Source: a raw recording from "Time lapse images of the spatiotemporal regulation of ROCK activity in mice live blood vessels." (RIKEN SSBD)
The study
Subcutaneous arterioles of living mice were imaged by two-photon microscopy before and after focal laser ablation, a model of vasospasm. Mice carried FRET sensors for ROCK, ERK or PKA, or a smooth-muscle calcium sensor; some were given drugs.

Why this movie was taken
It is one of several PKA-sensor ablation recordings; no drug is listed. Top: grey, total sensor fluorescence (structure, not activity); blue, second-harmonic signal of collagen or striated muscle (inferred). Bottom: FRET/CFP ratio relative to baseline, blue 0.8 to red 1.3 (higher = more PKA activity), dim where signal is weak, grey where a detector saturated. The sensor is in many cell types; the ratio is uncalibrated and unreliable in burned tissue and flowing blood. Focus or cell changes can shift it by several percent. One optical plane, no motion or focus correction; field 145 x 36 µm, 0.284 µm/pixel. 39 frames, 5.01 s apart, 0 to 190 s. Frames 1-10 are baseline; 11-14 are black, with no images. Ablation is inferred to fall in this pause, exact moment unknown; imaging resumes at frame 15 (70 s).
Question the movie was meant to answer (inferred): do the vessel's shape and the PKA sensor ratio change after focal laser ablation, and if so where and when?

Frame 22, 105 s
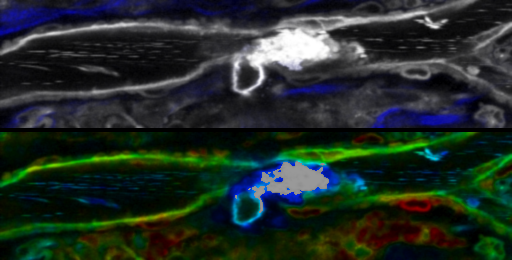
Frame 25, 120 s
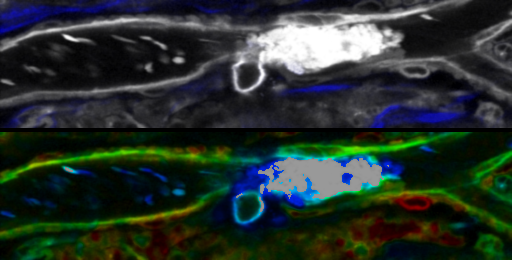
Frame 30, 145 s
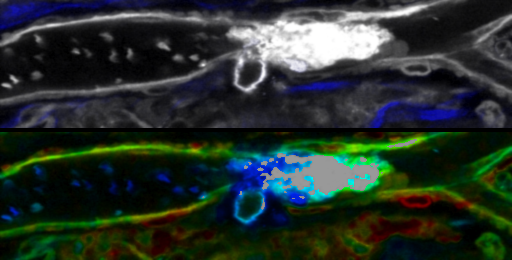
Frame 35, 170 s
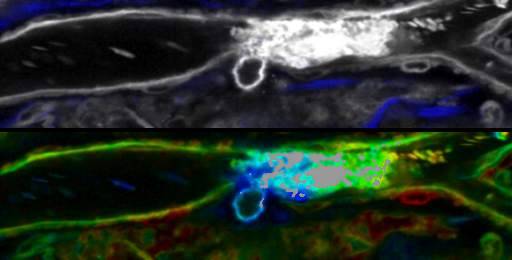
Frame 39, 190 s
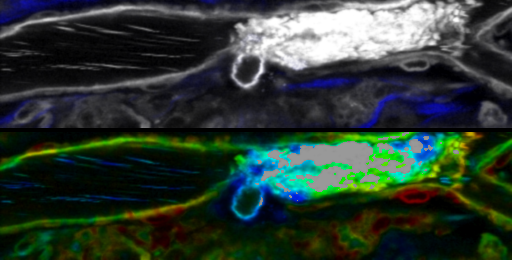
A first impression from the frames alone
Free upstream bodies shift their PKA ratio while flow is slow and return to low values when fresh blood arrives. Seen: upstream bodies are mostly low-ratio at 130-145 s. At 150-160 s, while flow is slow or intermittent, several read distinctly higher, including cyan-to-mid-scale bodies at 160 s. At 165-170 s the few bodies present are low again. The notes treat upstream blood as a constant low reference, and it is not. Inference: platelets held beside an endothelium releasing prostacyclin, or in accumulating adenosine, could raise PKA in seconds and then be replaced by naive cells. This would be a residence-time effect of stasis that restrains thrombosis. Different cell types, or dim edge pixels, could also produce the spread.

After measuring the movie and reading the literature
PKA signal rose in some stalled blood bodies
In one movie, 9 of 29 small free bodies, probably platelets, in blood stalled behind a clot showed a raised PKA-sensor ratio during about 10 s, 8 of the 9 near the vessel wall, against 1 of 66 in the frames before and after; whether individual cells changed is not known.

After laser injury a plug fills this arteriole and the blood upstream nearly stops, so that small bright bodies, probably platelets, become visible one by one. What cannot be tested comes first: no body could be followed from frame to frame, dwell time was not measured, and no drug or inactive sensor was used. The cause is therefore open.

What is seen is a brief rise in the PKA-sensor ratio of some bodies. At 150-160 s, 9 of 29 exceed 0.92, against 1 of 66 in the frames before and after. Near the wall it is 8 of 14 against 0 of 24; far from it, 1 of 13 against 1 of 30. Frame medians climb from 0.83 to 0.96 and are 0.82-0.85 afterwards, in all segmentation settings tried. The bodies are bright and unsaturated, background is 3-5% of their signal, and wall and tissue stay flat.

The return to low is less secure. The next frame has only five bright bodies, one near the wall, and that one still reads 0.90; later near-wall bodies come mainly from faster flow. Part of the drop is a change in which bodies are in view, though near one position equally bright bodies read 0.96 and then 0.82.

A wall-derived signal such as prostacyclin, acting on platelets in still blood, would give this pattern. Several results speak against a simple version. Flow was as slow at 130-145 s, when 0 of 32 slow bodies were high. Ratio does not follow speed among frames or bodies. The change in near-wall excess gives only p=0.057 by frame permutation. Another movie has a near-wall gradient in freely flowing blood, so optics may contribute. A different batch of bodies, passing from upstream or back from the plug, remains a serious rival.

The images are single-plane, smoothed, colour-coded snapshots 5 s apart. No projection was used, and smoothing is unlikely to create the rise, given the low background. But snapshots hide where bodies came from, and the display floor hides how low the low state is.

None of three other movies has an equivalent stall. In five slow frames of one, 3 of 15 non-fixed bodies exceeded 0.92 and none 0.95. This is one episode in one animal's vessel.

The record has no paper text, and the paper was not found. The nearest paper opened, a review (PMC7383902), reports PKA activation in platelets during thrombus formation. What is left as new is the near-wall rise in free bodies upstream. A brief controlled occlusion, with faster imaging, a platelet label, an inactive sensor and cyclooxygenase block, would decide.

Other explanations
1. A different batch of bodies, not a change in cells (about 27%): exposed upstream, in a branch, or returned from the plug. FOR: no tracking (lumen correlations mostly 0.22-0.49, best 0.61, inconsistent shifts); the plug's downstream end reads 1.03-1.09 in frames 31-39. AGAINST: no significant trend along the vessel (rho 0.25, p=0.19) and the plug's upstream end is only 0.85-0.88.
2. Optics: absorption by blood or changing haematocrit (about 13%). FOR: freely flowing blood in 200626_008 reads higher near the wall (0.896 against 0.847, rho -0.59). AGAINST: near-wall bodies in the main movie were 0 of 24 above 0.92 outside the window, one position differs by 0.14 in 5 s, walls stay flat.
3. Sampling of few bodies (about 12%). FOR: one episode, three frames, post hoc window, interaction p=0.057, uneven near-wall sampling in frame 34. AGAINST: ordered rise, six settings agree, near-wall 8 of 14 against 0 of 24.
4. Leukocytes or another cell type (about 4%). AGAINST: similar size (median 5.4 against 4.0 um2) and look.
5. Dim edges, wall halo, smoothing, saturation or motion (about 4%). AGAINST: 3-5% background, no brightness dependence, equally slow frames are low.

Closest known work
PMC7383902 (opened) is the nearest: a review of intravital FRET summarising Hiratsuka et al. SAME: PKA/ERK FRET-sensor mice, platelets in vivo, PKA activated almost simultaneously with ERK during thrombus formation; prostacyclin and nitric oxide are said to suppress thrombi via PKA. DIFFERENT, and what is left as new: free bodies in stalled blood upstream of a plug, high ones mostly near the wall, for three frames. The primary paper was not found and may contain more.
PMC4639615 (passages opened): review of platelet cAMP signalling. SAME: endothelial prostacyclin restrains platelets through PKA. DIFFERENT: no such imaging in the passages read.
PMC6387119 (opened): no match for platelet or thrombus.
PMC5514131 (abstract opening only): prostacyclin reverses platelet stress fibres in vitro.
PMC4565127 (abstract opening only): FRET sensor mice for platelet cGMP, not PKA.

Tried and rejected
- Following bodies by lumen correlation: failed.
- 'Slower flow means higher ratio': came out against. Frame rho 0.37, p=0.21; within window rho 0.09, p=0.65; 0 of 32 slow bodies high in frames 27-30.
- Wall distance as independent proof of an endothelial source: weakened by the gradient in freely flowing blood and frame-permutation p=0.057.
- Slow frames in 200706_04: 3 of 15 non-fixed bodies above 0.92, none above 0.95.
- Automatic segmentation elsewhere: 200706_04 and 200522_003 pick up fixed wall-like objects of 1.1 or more; pooled medians not used.
- First pass in the main movie also caught wall fragments of 1.0-1.1 in frames 19-29; the brightness cut removed most of them by frame 27.
- Whole-frame drift: rejected by stable references.

